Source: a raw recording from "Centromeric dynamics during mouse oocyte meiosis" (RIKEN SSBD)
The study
The collection contains confocal time-lapses of mouse oocytes in meiosis, on SUMO, PIAS ligases, Sgo2 and PP2A at centromeres, and on centromeric cohesion.

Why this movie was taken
It is one of several similar recordings of oocytes expressing Sgo2-SunTag. No treatment or genotype is stated. Left: fluorescence, with Sgo2-SunTag in green and H2B-mCherry (chromosomes) in magenta, a maximum projection of 10 planes 2.5 µm apart, so depth is lost and overlapping objects merge. Right: transmitted light, middle plane only. There are 141 frames about 2.1 min apart, 0 to 293.9 min; 2 are missing and black. Scale 0.085 µm per pixel, field 30 µm, so only part of the oocyte is seen. The stage at time 0 is not recorded. Whole-field jumps are probably microscope re-centring. Images are smoothed, gamma 0.8, with fixed contrast per channel for this movie; bleaching is uncorrected, so weak green may be background and slow dimming is ambiguous. There is no separate centromere marker.
Question the movie was meant to answer (inferred): where is Sgo2 relative to the chromosomes during meiosis, and does its signal change in place or strength over time?

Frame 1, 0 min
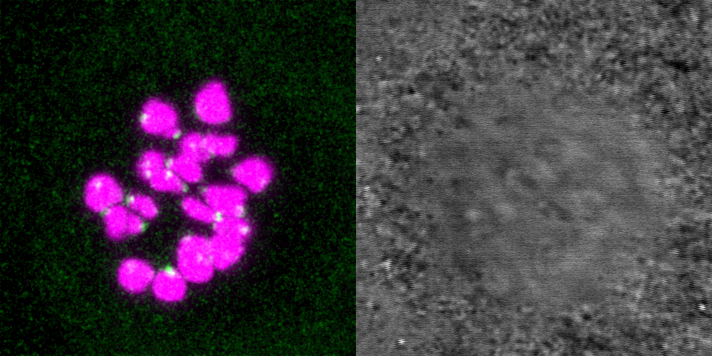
This is a mouse oocyte in meiosis I, probably late prometaphase or metaphase I. Its chromosomes are fully condensed and gathered in a group about 16-19 µm across, inside a round zone cleared of cytoplasmic granules, with no nuclear outline or nucleolus. That fits a spindle that has already assembled, though microtubules are unlabelled. The group looks like an open disc rather than a narrow plate, probably because the spindle is seen obliquely and the projection flattens its depth. H2B-mCherry shows compact bivalents: homologous pairs held together by crossovers and arm cohesion. Fewer than the expected 20 can be separated because the projection merges overlapping ones.

Sgo2-SunTag sits in small foci, many at chromosome ends or edges. Mouse chromosomes are telocentric, so these are probably centromeres. One bivalent at the group's edge carries foci on opposite tips about 3.2 µm apart, and elongated central bivalents tilt in roughly the same direction, as expected if homologous centromeres are already pulled toward opposite poles. The foci differ in brightness, but imaging planes 2.5 µm apart can miss a focus, so brightness is a poor guide to Sgo2 amount.

From other work, separase cuts arm cohesin at anaphase I to release homologues, while Sgo2 recruits PP2A, which keeps centromeric Rec8 dephosphorylated and uncleavable, so sister chromatids stay joined until meiosis II. The movie asks whether Sgo2 keeps this position and strength as the oocyte proceeds.

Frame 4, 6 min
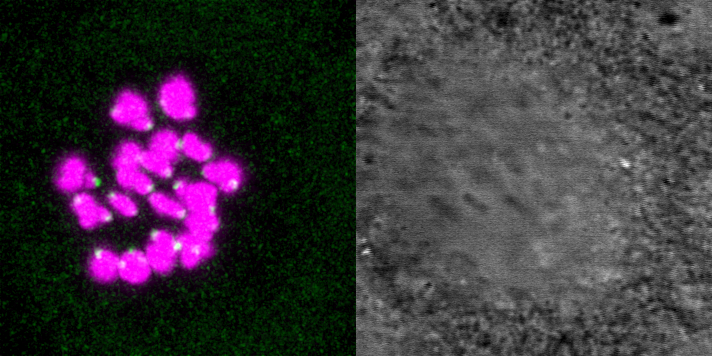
The bivalents jostle and turn slightly but keep their arrangement, so the oocyte stays in late prometaphase or metaphase I. The group remains 16-19 µm across with its open, ring-like layout, and its shift within the field is shared by the granule-free zone, so it is not chromosome movement along the spindle. Neighbours that overlapped have partly come apart, and several elongated bivalents, including some in the middle plane in transmitted light, lie roughly parallel. They had much the same tilt at the start, so this is probably the spindle axis seen in projection.

Sgo2-SunTag stays in foci at chromosome ends. One elongated bivalent near the centre shows a focus at each end at 2 min, strengthening the reading that these are its two homologous centromeres. The bivalent at the group's edge keeps a focus on each of two opposite tips, still 3.2-3.7 µm apart, one of them capping a narrow chromatin point; steady spacing fits homologues held under opposing pulls. Both of its foci dim together at 4 min and are stronger again by 6 min, as expected when centromeres slip between imaging planes. No change in Sgo2 amount is established.

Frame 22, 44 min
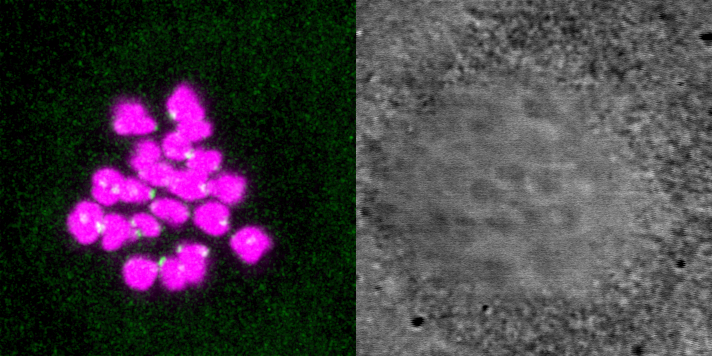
The bivalents rearrange around the group's outer part while keeping a common orientation, as in an oocyte whose bipolar spindle holds them but has not finished settling them. The ring-like layout loosens by 19-25 min as bivalents separate. One bivalent settles at the edge of the group, while another stands outside it at about 34-40 min and has rejoined by 44 min. The group still spans about 17-20 µm. In other mouse oocytes, bivalents first collect at the rim of the spindle equator and then stretch between the poles as the spindle elongates (PMC12457643). Sideways moves of outer bivalents would fit the end of that process, but the spindle is unseen here.

Pairs of Sgo2-SunTag foci 1.4-2.6 µm apart lie along one tilt about twice as often as along other directions on average, and elongated bivalents share that tilt. This supports a common spindle axis, foreshortened because it also points into the depth of the oocyte.

Sgo2-SunTag stays focal at bivalent edges and tips throughout. On the edge bivalent the two opposite foci remain 3.0-3.5 µm apart whenever both can be measured, so their flicker is depth sampling rather than repeated stretch and release. No sustained loss is seen.

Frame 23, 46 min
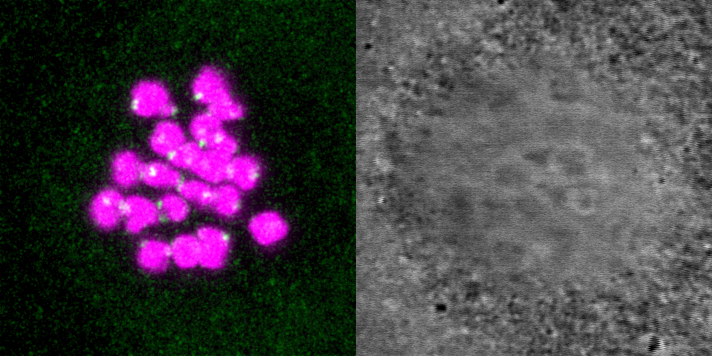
The oocyte's bivalents turn and change neighbours locally within the same oblique arrangement, so meiosis I has not advanced. Most of the group's displacement is shared by cytoplasmic granules and is not chromosome movement. Against that shared shift, a central elongated bivalent closes up on its neighbour, while two bivalents on the opposite flank draw apart. Small moves like these within 2 min fit bivalents still being adjusted on their microtubules, though drift in depth could make some of them.

The bivalent at the edge of the group shows both its Sgo2-SunTag foci clearly: one caps a narrow chromatin tip and the other sits on the opposite side, about 3.4 µm away. This pair has been present since the start with little change in spacing, so it probably marks two homologous centromeres under steady opposing pull, not a tip newly extended. Elsewhere, two foci about 1.3-1.5 µm apart stay on the same side of a small bivalent; they could be its own two centromeres seen nearly along the spindle axis, or one could belong to its neighbour. The bivalent lying farthest out shows no clear focus now, although it showed a bright one minutes earlier, another likely depth effect. Sgo2 keeps its position with no measurable change in amount.

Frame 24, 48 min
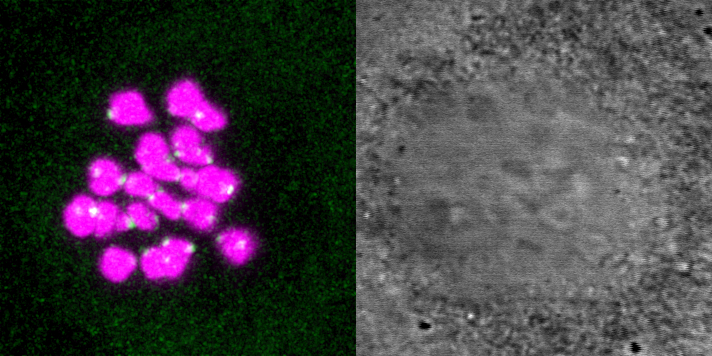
The oocyte stays in late prometaphase or metaphase I: individual bivalents are nudged past one another while the group keeps its 16-17 µm spread. Cytoplasmic granules share most of its shift, so only relative moves count. One bivalent at the group's edge separates from its neighbours, while the adjacent two close into a single overlapping mass. These opposite moves fit continuing adjustment on the spindle, though depth drift could contribute.

The edge bivalent that showed two opposite Sgo2-SunTag foci at 46 min now shows only one, and its narrow tip looks blunt. The missing focus has dropped out and come back several times before at nearly the same place and spacing, so the centromere has probably slipped between imaging planes; a brief loss of pull is possible but not needed.

The outlying bivalent regains its Sgo2-SunTag focus, which was absent at 46 min but visible at 44 min and earlier, so this is also reappearance rather than new loading. The paired foci on the small bivalent give way to one bright focus beside a neighbouring chromatin lobe, probably by rotation or overlap. Sgo2 stays focal, with no sustained gain or loss.

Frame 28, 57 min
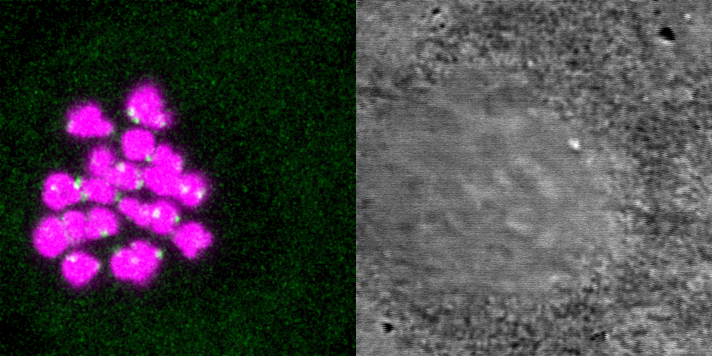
Several bivalents show their alignment with the spindle axis more clearly, though the arrangement has not really changed. At 52 min several elongated central bivalents share a tilt, at least two with Sgo2-SunTag at both ends, as expected if homologous centromeres are pulled toward opposite sides. Two neighbours keep tapered, Sgo2-tipped ends facing each other through 55 min, and by 57 min one looks rounder. The shared tilt is the one the bivalents have had since the start, so this is probably continuing biorientation that comes in and out of view as bodies turn or shift in depth, not a brief state that then fails.

The bivalent at the group's edge supports this. It shows its two opposite foci brightly at 52 min, and although both are fainter at 55-57 min they remain 3.4-3.7 µm apart. Its narrow tip looks blunter without any shortening of the distance between centromeres, so steady tension is more likely than stretch and release.

The outlying bivalent closes the remaining gap to its neighbour by about 50 min, a shift of at most 1 µm. The group still spans 15-17 µm, and Sgo2 remains focal with no sustained change.

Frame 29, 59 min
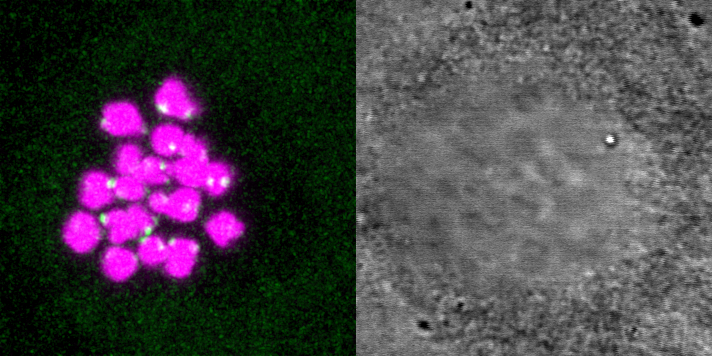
The oocyte remains in late prometaphase or metaphase I, its bivalents still turning and separating locally. Cytoplasmic granules share the nearly 3 µm displacement of the whole group, so it is not chromosome movement on the spindle. Beyond that shift, two overlapping bivalents move about 1 µm away from their outer neighbour and close up on each other. Sgo2-SunTag now marks the newly exposed side of this mass and also its opposite side, as expected if centromeres are pulled in different directions, but the overlap hides whether both foci belong to one bivalent.

Beside it, a broad chromatin mass resolves into two bodies, probably neighbouring bivalents uncovered by movement or rotation rather than homologues separating. A focus on one faces a focus on the mass above, so centromeres of different bivalents lie close together.

One bivalent at the group's flank keeps its two foci about 1.3 µm apart while their axis turns slightly, and the edge bivalent keeps its opposite pair at about 3.6 µm. These distances are projected, so the difference may be one of tilt rather than stretch. Elsewhere foci brighten or fade singly, with no sustained Sgo2 change.

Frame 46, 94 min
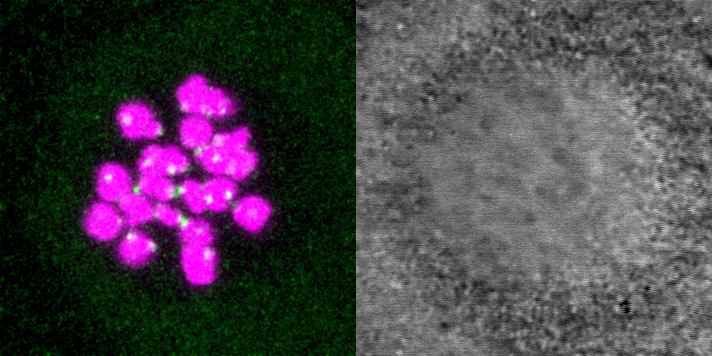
The bivalents settle: they change places less from frame to frame and hold their orientation, as expected of an oocyte completing alignment in metaphase I. The bivalent on one outer flank keeps its two opposite Sgo2-SunTag foci, about 2.6-3.9 µm apart with the widest values at 63-69 min. The pair has been there since the start, so it is probably a stably bioriented bivalent whose homologous centromeres are under lasting pull. One focus fades at times without the spacing collapsing.

Several peripheral bivalents point foci into the group and their bulk outward. By 82 min two side-by-side bodies have also turned into a radial column, with a focus at its inner end. In other mouse oocytes, chromosomes gather at the rim of the spindle equator before all of them stretch between the poles (PMC12457643); the same forces may act here, with microtubules unseen.

A central bivalent has foci at opposite ends around 71-76 min, but this view is later lost as it turns or overlaps a neighbour. The group still spans 16-18 µm, the disc expected of a plate seen obliquely. Sgo2 shows no loss. Its brightest foci are, if anything, slightly brighter than at the start, but the cytoplasmic background has risen too, so more reporter or a change in focus could explain it.

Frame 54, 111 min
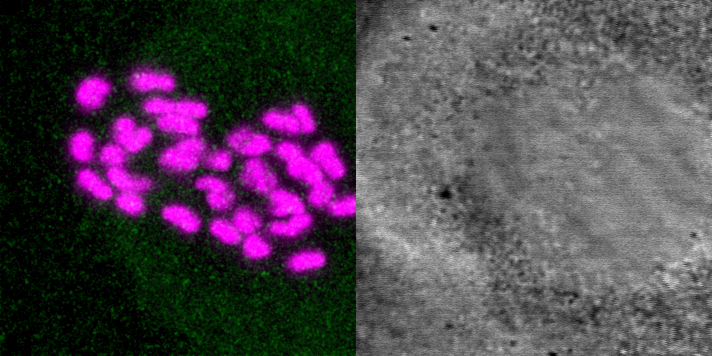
The oocyte enters anaphase I: arm cohesion is lost and homologous chromosomes separate. The bivalents keep their arrangement until 103 min, then appear as many smaller bodies at 105 min. By 109 min these spread apart, and by 111 min two groups are pulling away from each other across more than 24 µm, with faint spindle-like streaks between them. Separable bodies roughly double, from about 15 to 30, which fits bivalents splitting into sister pairs, probably after APC/C activated separase.

Sgo2-SunTag foci persist at 105 min, weaken at 107 min, become few and faint by 109 min and are not distinct at 111 min, while H2B stays bright. So fast a loss is not bleaching; Sgo2 probably leaves centromeres or is degraded, after protection has done its main work at separase activation. Whether Rec8 still joins the sisters cannot be seen directly.

The two homologue sets part along the same tilt that pairs of Sgo2 foci had held throughout, so the bivalents were probably already bioriented along this axis: the broad disc was a metaphase I plate seen obliquely, its depth hidden by projection. At first the separated homologues overlap in view; elongation of the spindle, and perhaps its tilting toward the image plane, then brings the gap into sight.

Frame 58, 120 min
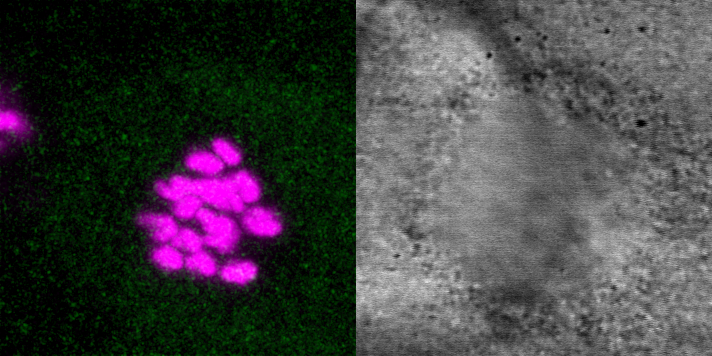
The oocyte carries anaphase I through: the two homologue sets move apart until a wide chromosome-free gap separates them. They nearly touched at 111 min; the gap reaches roughly 5 µm by 118 min and about 10 µm by 120 min. The departing set blurs and dims as it leaves the field and imaged depth, so its weaker H2B signal is not chromatin loss. A few chromosomes trailed between the sets, but none bridges the gap in view at 120 min. One keeps a faint tail pointing back across the gap, as expected if centromeres lead and arms drag.

The set still in view draws together from about 14 to 12 µm but keeps separate, condensed bodies, probably sister pairs. Shortening kinetochore fibres and an elongating spindle midzone probably drive this. A dark cortical boundary sharpening beside the spindle by 118-120 min could be a polar-body furrow, but ingression is unproven. No distinct Sgo2-SunTag foci return, even in sharply imaged chromosomes, supporting real loss from centromeres.

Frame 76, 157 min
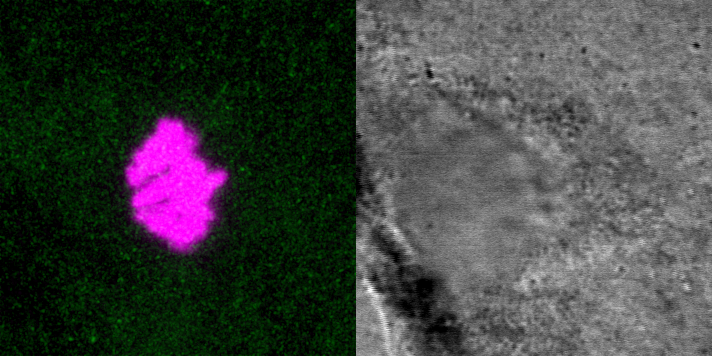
The oocyte completes the segregation of meiosis I and passes into the short interval between the divisions: its retained chromosomes pack together, then begin to loosen. Between 120 and 132 min the set shrinks from about 12 to 10.5 µm long and its separate sister pairs merge into one H2B-dense mass. This fits telophase-like clustering as the anaphase spindle shortens and is remodelled. Packing then slows, leaving a mass about 7.5 µm wide by 151 min. At 157 min grooves reopen and one chromosome projects from the side; chromosomes may be starting to separate, although rotation could also expose them.

In other mouse oocytes this stage is interkinesis, reached about 40 min after anaphase onset, lasting about 40 min, with chromosomes maximally gathered and partly decondensed (PMC6680117). The timing fits, but H2B is at the display limit in the mass, so decondensation cannot be judged. No nucleus-like outline forms, as expected because oocytes keep or quickly restore Cdk1 activity and skip S phase. The other set is out of view from 122 min. The granule-free zone now reaches a thick cortical boundary, consistent with polar-body formation, but abscission is not visible.

Sgo2-SunTag foci remain absent: nothing on the chromatin rises above the background, though dense H2B could mask very weak foci.

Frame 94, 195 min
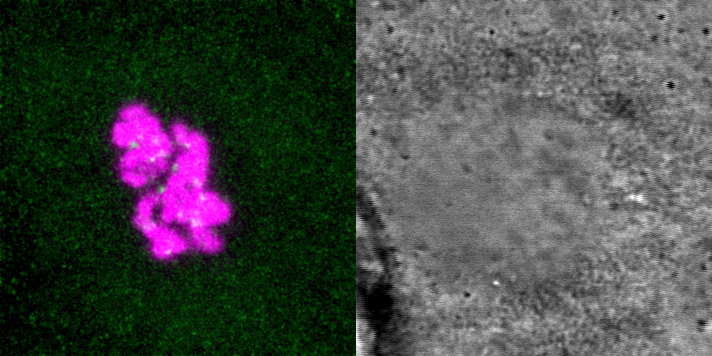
The oocyte enters prometaphase II: its chromosomes separate from the packed mass without an interphase, and Sgo2 returns to them. Loosening is gradual to 176 min, as grooves and small gaps open. By 189 min a cleft divides the mass into two clusters, and at 195 min these draw further apart as the set lengthens from about 11.5 to 13.5 µm. The clusters are irregular and both stay in view, so this is probably a new spindle pulling sister pairs individually, not anaphase II. The granule-free zone also broadens around them, consistent with spindle assembly, though microtubules are unlabelled.

Sgo2-SunTag foci are barely detectable at 183 min, clearer at 189 min and numerous at 195 min, many near inner edges of chromatin. Some lie in gaps, so unmasking by thinner H2B cannot easily explain them all; Sgo2 is probably being reloaded at centromeres. In other work, Bub1-phosphorylated H2A recruits shugoshin; renewed Cdk1 activity and new synthesis may contribute here. Whether this Sgo2 protects Rec8 again is untested.

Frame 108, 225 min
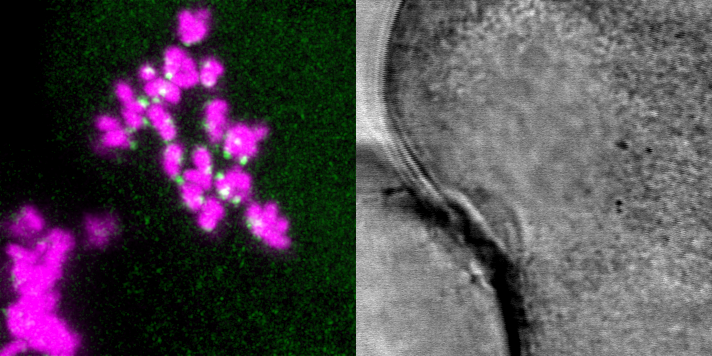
The oocyte advances through prometaphase II: its retained chromosomes scatter into individual bodies, while Sgo2 concentrates at their tips. Loosening is modest to 199 min; pieces then detach, and by 210 min many arms point outward from a central line of Sgo2-SunTag foci, as if centromeres engaged an assembling spindle. The spread peaks near 23 µm at 222 min, and at 225 min the set spans 21-22 µm and shows about 20 bodies, consistent with sister pairs rather than separated sisters, so this is not anaphase II. In other mouse oocytes entering meiosis II, chromosomes make strong, parallel moves toward the spindle poles, a few as far as 15 µm (PMC6680117), and the same could drive this spread; a plate seen obliquely cannot be excluded.

Foci brighten at separated tips and in gaps, so Sgo2 reloading now looks firmer. Some lie in close pairs, possibly sister centromeres, although neighbours could contribute.

A second chromatin set, visible from 210 min, lies beyond the oocyte's cortical boundary, strongly supporting first polar-body formation. It stays clumped and carries a few discrete Sgo2 foci, fewer and dimmer than the oocyte's. The compartment's weaker green background suggests a smaller Sgo2 pool, but depth and dense H2B complicate comparison.

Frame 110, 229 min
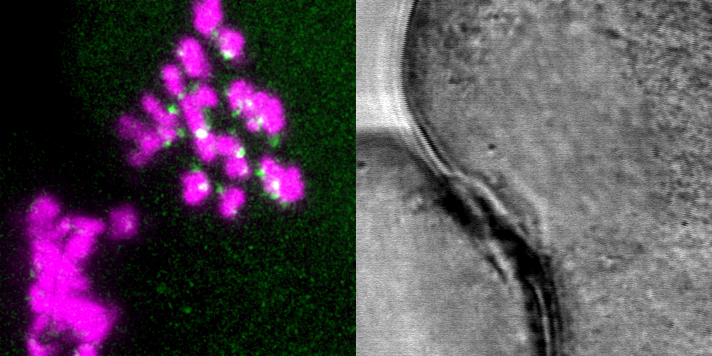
The oocyte is still in prometaphase II, with individual sister pairs being moved and turned by what is probably a spindle whose attachments are not settled. The cortex and polar-body chromatin share about 2 µm of displacement, so only moves beyond that count. On that basis, the cluster at one end of the set comes about 2.5-3 µm closer to the rest, while the set shortens from roughly 21-22 to 19 µm, although its outermost body is partly cut off by the field edge. Two bodies on the polar-body side meanwhile become separated from their neighbours. This mixture fits uneven microtubule pulls, with the set starting to draw in along its length; tilting of the spindle could also shorten the projection.

Centromeres face inward more clearly: several peripheral bodies carry Sgo2-SunTag on their group-facing side, and one flank fans its arms outward from inner foci. A rosette-like prometaphase arrangement, or an obliquely viewed forming plate, would explain this. Sgo2 remains focal; the intense central focus at 229 min may be overlapping centromeres rather than new loading. The polar-body set stays clumped, with its few dimmer Sgo2 foci.

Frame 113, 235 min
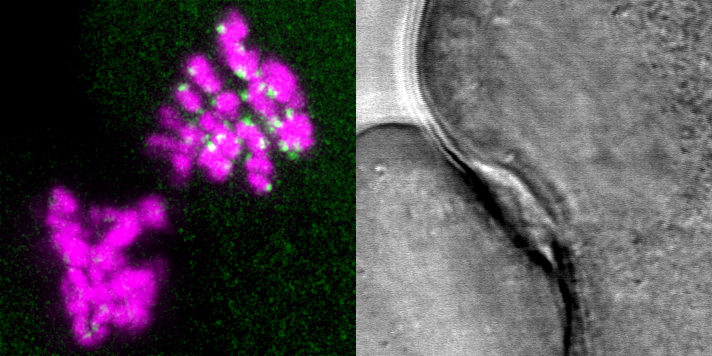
The retained sister pairs draw together into a tighter group, the first clear sign that the oocyte's meiosis II spindle may be gathering them, though no plate forms. The set shortens from about 19 to 15-16 µm, mostly by 233 min, while the roughly 2 µm displacement shared with the cortex is not congression. The two bodies that had separated on the polar-body side close back onto their neighbours, and a gap between two clusters on the opposite flank narrows. Stronger or better-balanced microtubule attachments could do this; spindle tilt could shorten the projection too.

Sgo2-SunTag remains in discrete foci, some in pairs about 0.8 µm apart at 233 min, as expected for sister centromeres. By 235 min a few peripheral bodies show foci on their outward ends, so the inward-facing arrangement I described at 229 min was not stable or uniform. The intense central focus also disperses, favouring overlap over extra loading.

The polar-body outlier rejoins its clump, whose Sgo2 stays faint.

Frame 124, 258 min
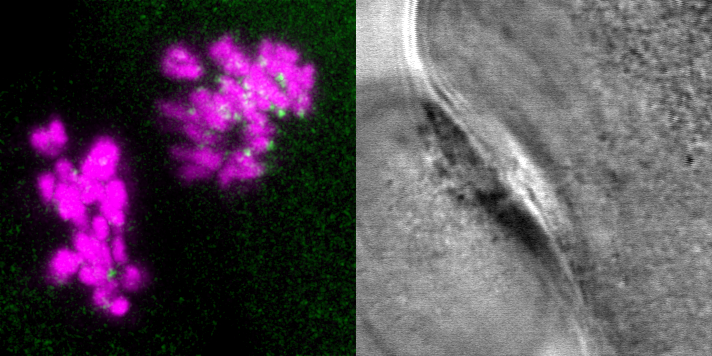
The retained sister pairs stay gathered, so the compaction seen by 235 min persists, but the oocyte still shows no clear metaphase II plate. An internal gap closes by about 250 min, yet one sister pair stands apart at 258 min and new gaps open. The set is then about 13-14.5 µm across, consistent with attachments still being corrected or with a plate viewed obliquely. Faint parallel streaks in the granule-free zone could be spindle fibres. Sgo2-SunTag remains focal, mostly within or along the set; the weaker H2B and sparse foci on the polar-body side probably reflect depth.

The polar-body set changes more: its clump lengthens from about 14 to 17 µm by 246 min and resolves into compact bodies, with one separated at the end by 244 min. These chromosomes remain condensed; microtubule pulling or passive loosening could spread them. They still carry a few discrete Sgo2 foci, clearest in a small one that stays near one end from 248 to 258 min. Polar-body centromeres can therefore hold Sgo2, though at fewer or dimmer sites than the oocyte's.

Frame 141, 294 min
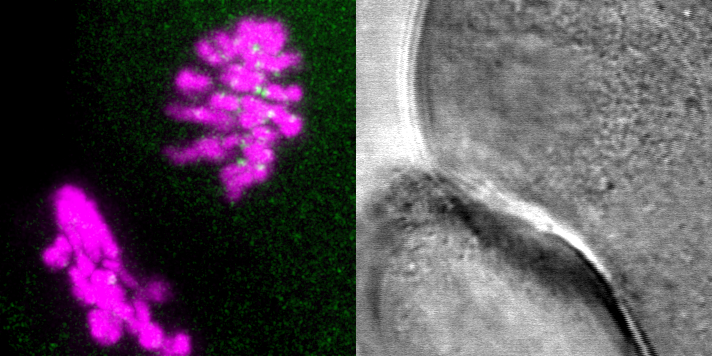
The oocyte's sister pairs become more ordered, now suggesting a loose, obliquely viewed metaphase II plate. From 271 min they increasingly lie side by side, and by 294 min form a column about 15-16 µm long. Most Sgo2-SunTag foci follow its core while chromosome arms project outward, most clearly toward the outer cortex. This fits telocentric centromeres gathered near a spindle equator. Streaks crossing the column around 271-277 min could be spindle fibres, but poles and stable biorientation remain unproven.

The polar-body chromosomes stay condensed, and many pack into a rod that turns together with the oocyte-polar body boundary, so deformation or rotation of the polar body may carry them. A thin chromatin strand along the oocyte-facing side could be a stretched or obliquely seen chromosome. Sgo2 there remains sparse.

Neither set divides. The oocyte's foci persist to the end, somewhat dimmer than at 218-235 min, which depth or bleaching could explain, so reloaded Sgo2 remains through this alignment. Its presence does not prove protection: in mouse oocytes made to activate separase during metaphase II arrest, pericentromeric cohesin was cleaved, so it was not robustly protected (PMC12436617). Here sisters could stay joined mainly because separase is held inactive; cohesin, PP2A and separase are not shown.

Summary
Cohesin along chromosome arms holds homologues together until anaphase I. In other work, Sgo2-PP2A protects centromeric cohesin so that sisters stay paired until meiosis II. At 0 min this oocyte is probably in late prometaphase or metaphase I, seen obliquely: condensed bivalents carry Sgo2-SunTag foci at tips and edges, and pairs of foci share one tilt, the direction in which homologues later part. One edge bivalent keeps opposite foci about 3.3 µm apart for 100 min, as expected of steady biorientation.

Between 103 and 111 min the bivalents split, separable bodies roughly double and the homologue sets part, while Sgo2 foci disappear. The gap reaches about 10 µm by 120 min. The retained set packs together until about 151 min without forming a nucleus, matching the interkinesis timing reported elsewhere (PMC6680117). Sgo2 foci return at 183-195 min as sister pairs loosen and then scatter, to about 23 µm at 222 min. Polar-body chromatin is visible beyond the cortex from 210 min. The sister pairs regroup by 235 min and form a loose, plate-like column by 294 min, with Sgo2 still present and no second division.

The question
The movie answers this partly. Location is fairly clear: Sgo2-SunTag forms foci at chromosome tips and edges in meiosis I (0-103 min), and along the inner core of the chromosome set late in meiosis II (294 min). Centromeres are the likely site in these telocentric chromosomes, but no centromere marker confirms it.

Strength changes clearly in outline. Foci persist at 105 min, are few and faint by 109 min, indistinct at 111 min, and return as barely visible at 183 min and numerous by 195 min. Bleaching cannot explain recovery. A second oocyte from the same session loses its foci just after anaphase I and regains them about 70 min later, so the cycle is not peculiar to this cell. Flicker of single foci is unresolved because planes 2.5 µm apart, overlap and dense H2B alter them. Protection of cohesin was not tested.

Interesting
1. Chromosomes lack detectable Sgo2 foci for about 70 min between divisions, although bivalents split while foci are still present. Endogenous Sgo2 is also largely displaced at this transition, and cohesion may then depend on undetectable Sgo2 or on the SUMO pathway, whose ligase PIAS is needed after anaphase I; control of separase by cyclin B1-Cdk1 is required too (PMC12436617). I am confident of the signal loss, less so of complete Sgo2 absence. Image Sgo2, Rec8 and a separase sensor through this interval, and block SUMO or deplete Sgo2 only after anaphase I.

2. Polar-body chromosomes stay condensed and carry a few discrete Sgo2 foci, fewer and dimmer than the oocyte's. The polar body may inherit too little Sgo2 or lack recruiting kinase activity. Confidence is moderate for the difference and low for its cause, because depth and dense chromatin could hide foci. Image both sets at matched depth with a centromere marker, and stain for phosphorylated H2A.

3. Sister pairs spread to about 23 µm at 222 min, then contract to 15-16 µm by 235 min. A second oocyte also scatters and regroups, and poleward moves of up to 15 µm are known at prometaphase II entry (PMC6680117). The new spindle may disperse chromosomes before gathering them, although spindle tilt could contribute to the change. Track chromosomes in 3D with labelled microtubules, with and without mild spindle inhibition.

